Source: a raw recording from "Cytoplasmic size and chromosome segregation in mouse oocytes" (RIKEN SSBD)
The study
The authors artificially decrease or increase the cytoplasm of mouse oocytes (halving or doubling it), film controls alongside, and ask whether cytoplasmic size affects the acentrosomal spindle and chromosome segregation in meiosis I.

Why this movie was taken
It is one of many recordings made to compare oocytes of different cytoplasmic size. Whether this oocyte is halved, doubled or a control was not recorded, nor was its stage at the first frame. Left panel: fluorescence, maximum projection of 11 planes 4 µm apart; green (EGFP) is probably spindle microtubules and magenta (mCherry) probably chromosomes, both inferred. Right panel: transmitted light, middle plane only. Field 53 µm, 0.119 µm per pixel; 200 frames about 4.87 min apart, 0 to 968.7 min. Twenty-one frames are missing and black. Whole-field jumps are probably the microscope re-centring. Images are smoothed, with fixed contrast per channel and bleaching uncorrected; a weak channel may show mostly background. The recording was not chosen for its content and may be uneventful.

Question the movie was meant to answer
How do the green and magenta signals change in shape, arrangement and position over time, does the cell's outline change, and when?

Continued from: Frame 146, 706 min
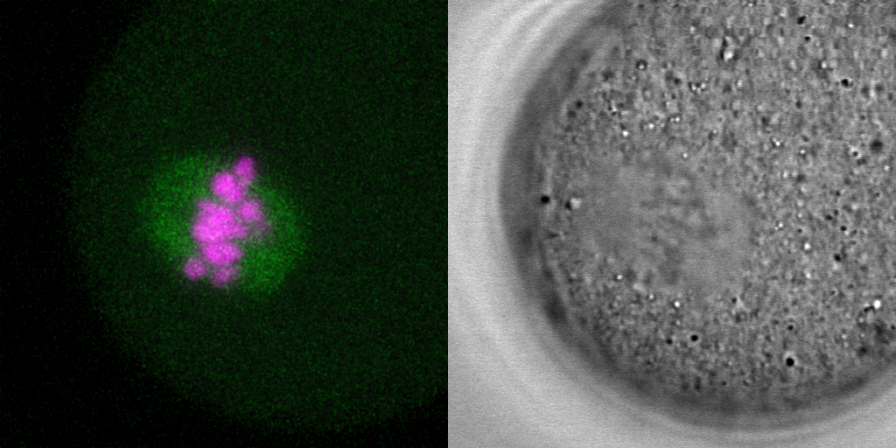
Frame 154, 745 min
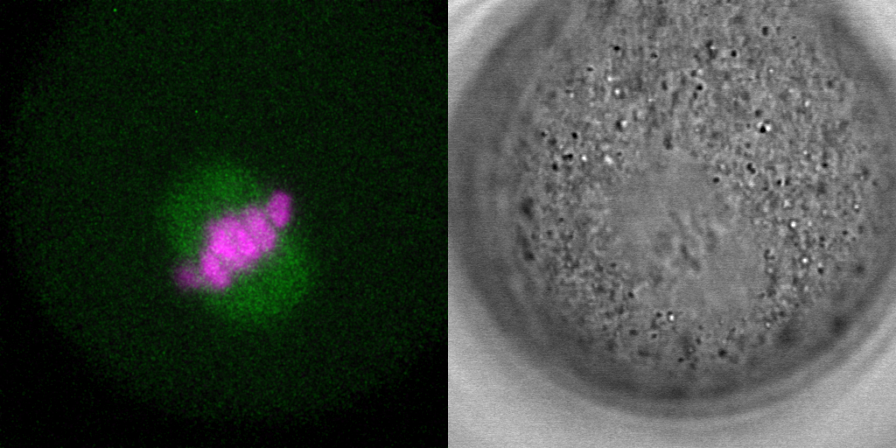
The oocyte stays in metaphase I, about 12 h after nuclear breakdown, with its homologues still joined. Bodies on both sides of the plate's midline are gathered into a narrower band by 730 min, which stays about 6 µm wide through 745 min. The group I suspected of persistent misalignment no longer stands apart, so tilt, or bivalents that later congressed, explains it better. One or two bodies still overhang the spindle's flank at each end of the plate.

Bar-like bivalents reappear along the spindle axis at 730 and 740–745 min, so homologues are probably still under tension while APC/C remains restrained.

Plate and spindle turn together by about 50° by 725–730 min, then about 30° back, while surrounding granules change, consistent with continued rolling. In projection the spindle, still about 21 µm long and blunt, moves closer to the cell centre. The broad, blurred rim suggests a focal plane away from the equator, so its offset may now lie in depth; this does not show true centring.

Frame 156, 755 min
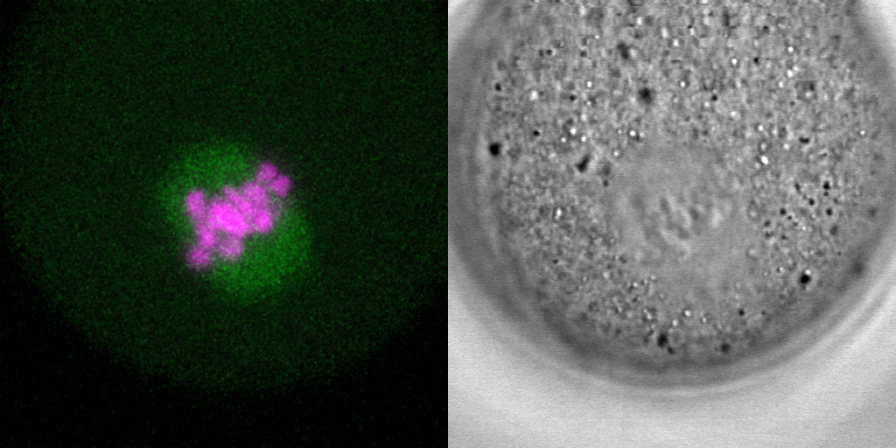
The oocyte stays in metaphase I, with its homologues not yet separating into two groups. By 750 min the chromosome band has loosened from about 6 to 9 µm along the spindle axis, and it keeps that form through 755 min. One body now sits about 4 µm off the midline, in the spindle half facing the cell interior, while a few others project less far on the opposite side.

Different granules surround the spindle, including several large dark ones, and the bar-like bivalents become rounder clumps. Further rolling, which tilts the plate, therefore probably explains much of the widening. However, an outlier has returned on the inner side, where I saw a group at 681–706 min, so I dismissed persistent misalignment too readily at 745 min. A bivalent repeatedly leaving the plate could still be prolonging checkpoint signalling.

The spindle remains a blunt barrel about 21 µm long, its nearer end roughly 10 µm from the cortex, so migration is still not evident.

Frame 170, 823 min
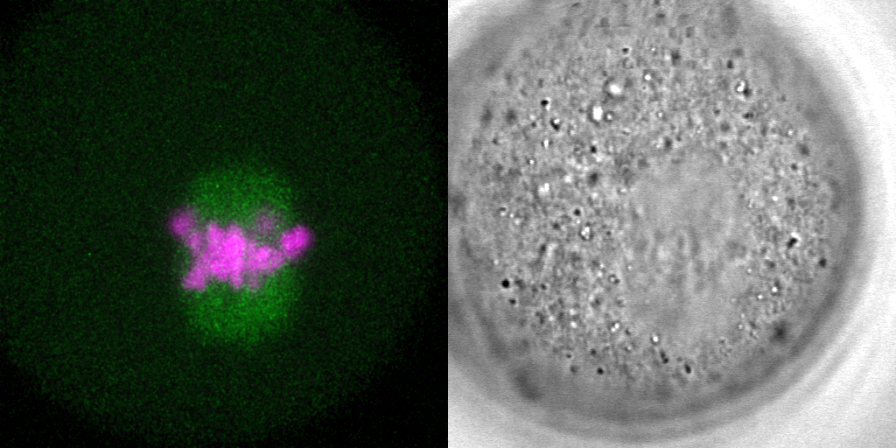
The oocyte remains in metaphase I, about 13 h after nuclear breakdown, but its bivalents are less well aligned than I have been allowing. From 779 to 813 min the chromosome band flares at its ends: outer bodies sit up to 4–6 µm off the midline in both spindle halves, while a continuous mass bridges the middle. A flat plate seen obliquely should be widest in the middle and taper at its ends, so tilt alone does not explain this. Peripheral bivalents on the spindle surface probably lie off the equator, or the plate is bent.

By 823 min the centre is about 7–8 µm wide, and one flank's bodies have drawn closer to the equator. That reversal and the unbroken centre argue against anaphase. The inner-side outlier persists through a roughly 35° turn with changing granules, making genuine misalignment, and hence prolonged checkpoint signalling, more plausible.

The spindle stays blunt, about 21–22 µm long, without clear migration or polar body formation.

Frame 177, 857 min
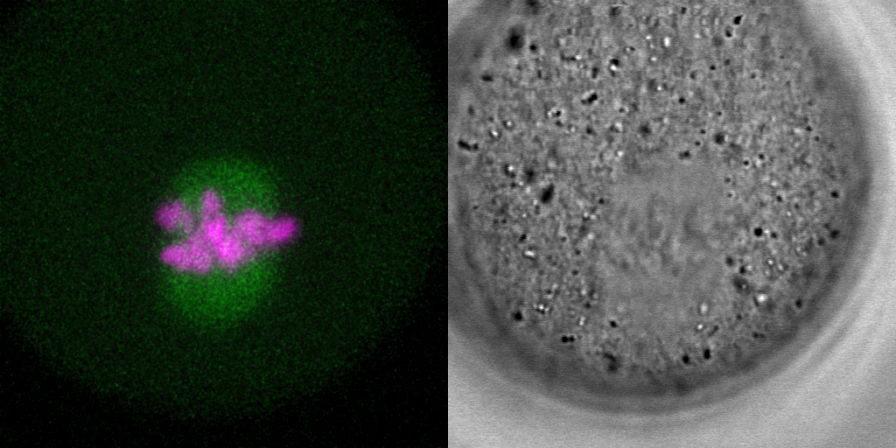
The oocyte remains in metaphase I, nearly 14 h after nuclear breakdown, with bivalents moving around the equator but not settling into a clean plate. One flank of the chromosome band stays forked throughout. Its two bodies sit about 7 µm apart on opposite sides of the midline through 837 min and only about 5 µm apart by 857 min, so one or both have probably moved back toward the equator. Meanwhile a short bar extends about 4–5 µm into the inner spindle half. It may be another bivalent displaced or stretched along the axis, so the recurring outlier need not be one chromosome.

Granules keep changing around the spindle, so rolling and tilt contribute, but a fork lasting over 30 min supports real misalignment and probably continued checkpoint signalling. Bar-like bivalents at 832–837 min still suggest tension.

The chromosome mass stays continuous across the middle, the blunt spindle is still about 21 µm long, and no polar body bulges out, so anaphase has not begun.

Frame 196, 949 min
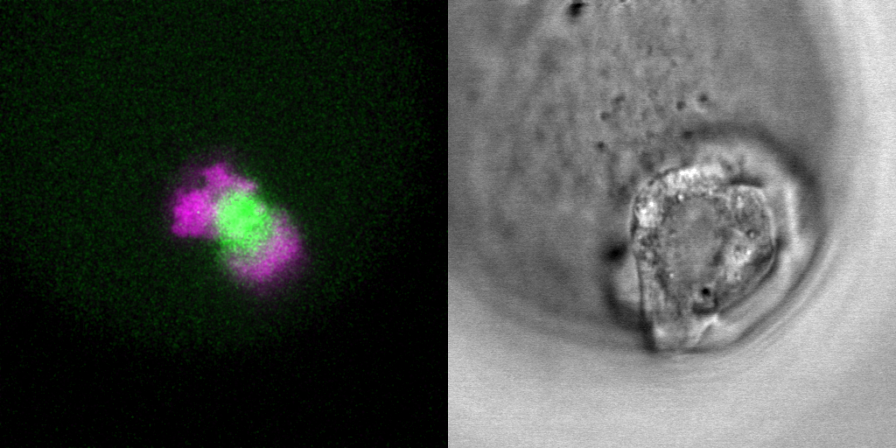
The oocyte has finally entered anaphase I, about 14.4 h after nuclear breakdown, and is shedding a polar body from a spindle lying along its cortex. The plate is whole and compact through 881 min, its fork largely closed. At 886 min the chromosomes open out as the spindle lengthens from about 20 to 24 µm; by 891 min two groups lie about 10 µm apart, and by 901 min about 19 µm. APC/C has probably triggered separase. No chromosomes are visible left between the groups, but unequal numbers cannot be excluded.

By 891 min the surface bulges over both chromosome groups, and a furrow between the bulges crosses the spindle midzone. The spindle must therefore lie just beneath the cortex and nearly parallel to it, at a depth the projection concealed. In other mouse oocytes, such spindles furrow early because their midzone is close to the cortex (PMC6168559). Both bulges swell, to about 25 µm and 17 by 28 µm by 905 min. One becomes the polar body; the other is no longer outlined at 910 min, so it probably sinks back into the oocyte, although the focal plane also changes.

Microtubules brighten between the groups and disappear beyond them, forming a central spindle that narrows from about 12 to 7–8 µm by 920 min, probably as the contractile ring closes. From 910 min the groups look closer, about 11–12 µm, probably because the axis tilts in depth.

The large polar body crumples from about 925 min. In another oocyte of this dataset the polar body crumpled and then smoothed within an hour, so this need not be degeneration.

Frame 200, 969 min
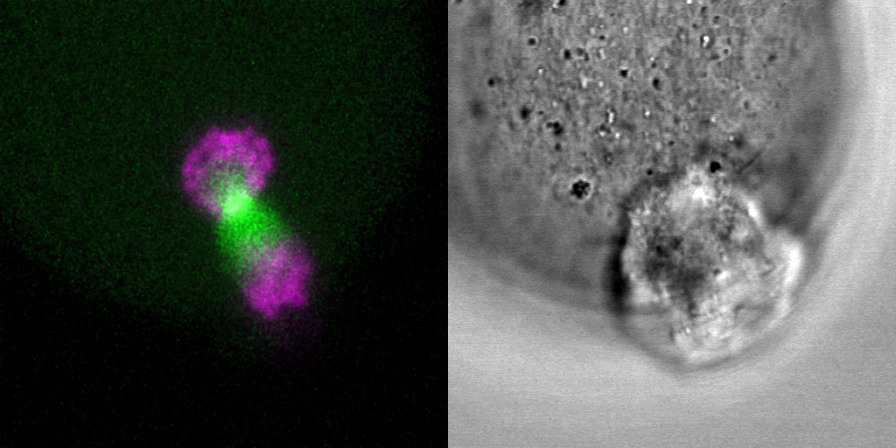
The oocyte is finishing meiosis I and may be starting to organise its meiosis II chromosomes. From 954 min, the retained set spreads from joined clumps into a hollow ring about 10–11 µm across, with weak microtubule signal inside. Meanwhile the two sets go from about 8 to 14 µm apart as their axis turns by roughly 30°, so tilt in depth explains much of the earlier closer spacing. A ring lying across that axis should look thinner in such a side view, so the chromosomes probably rearrange too, perhaps around new polymer, though no bipolar second spindle is visible. In another oocyte of this dataset, the retained chromosomes spread similarly about 75 min after anaphase and then formed a second spindle, which favours this reading.

The central spindle tapers into a bright focus about 4 µm wide near the border between oocyte and polar body, and fans out toward the polar body's chromosomes. This suggests a closing furrow compacting microtubules into a midbody; severing is not shown.

The polar body remains crumpled, and its chromosomes stay in one mass, so nothing here points to degeneration. No chromosomes are visibly stranded between the sets, but equal segregation cannot be judged.

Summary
A mouse oocyte builds its meiosis I spindle without centrosomes: microtubules assemble around the chromosomes, are sorted into two poles, and align the bivalents until APC/C activation normally releases the homologues. Here the nucleus breaks down at about 15–29 min, and the nucleolus disperses as chromatin collapses into a mass. The chromosomes form an open ring by 49 min and separate bivalents by 73 min. Microtubules rise sharply between 34 and 58 min and keep accumulating until about 131 min, forming an elongated mass whose axis first points at the nearest cortex. That axis swings by about 70° between 161 and 219 min and then settles as a clearly bipolar spindle by 234–248 min. Bivalents loosen again until about 302 min, then form a plate, seen face-on at 385–428 min and edge-on at 497 min. Metaphase lasts until at least 881 min, with some bivalents repeatedly off the equator. Homologues begin separating at about 886 min, 14.4 h after breakdown, and form two groups by 891 min. Two surface bulges with a furrow between them appear over the groups at 891 min; one becomes a large polar body, the central spindle narrows, and by 969 min the retained chromosomes form a ring.

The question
This movie answers the shape and arrangement parts clearly. Presumed chromatin goes from a nucleolar rim (0 min) to scattered bivalents on a microtubule mass (219 min), a plate (394 and 745 min), then two sets (from 891 min). Microtubules go from diffuse signal to a blunt barrel about 20 µm long, then a tapering central spindle. Position is answered only partly: the oocyte rolls and the projection hides depth. The spindle's outer side comes within about 2–5 µm of the cortex at 414–443 and 584–613 min, and the bulges at 891 min show it lying beneath and nearly parallel to the cortex; when it got there cannot be judged. The cell tapers at 24–34 min, just after nuclear breakdown, then is round and about 56–58 µm across until the bulges form at 891–905 min. That is small for a mouse oocyte (70–80 µm in PMC4728387) and would fit a halved one, but cell size was not recorded, so its effect is not answered.

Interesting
1. Anaphase comes 14.4 h after breakdown, against 7–9 h in other work (PMC6168559) and about 7–8 h in two other oocytes of this dataset, one of them only slightly larger, about 60 µm across. Small size alone therefore does not explain it. Bivalents recur off the equator (681–857 min), so incorrect attachments may prolong checkpoint signalling; imaging stress or poor APC/C activation could also delay it. The delay is certain, the cause is not. Test: image kinetochores and Mad2, inhibit Mps1, and vary light dose.

2. The spindle enters anaphase nearly parallel to the cortex and raises a bulge over each chromosome group, but only one becomes a polar body, 17 by 28 µm at 905 min. Two other oocytes of this dataset do the same. Competition between the two poles for the cortex, followed by spindle tilting, may decide which set is expelled; a focus change hides how the other bulge disappears. I am confident of the paired bulges, less sure of how one is lost. Test: label actin and membrane and film the division in three dimensions at one-minute intervals.

3. The oocyte's chromosomes form a hollow ring after anaphase (954–969 min), with weak microtubule signal inside. New meiosis II polymer may be pushing them outward, as suspected at 49 min; partial decondensation or the viewing angle are alternatives. Another oocyte of this dataset spreads its chromosomes similarly and then forms a second spindle, so confidence is moderate. Test: film longer at finer depth sampling, and depolymerise microtubules just after anaphase.

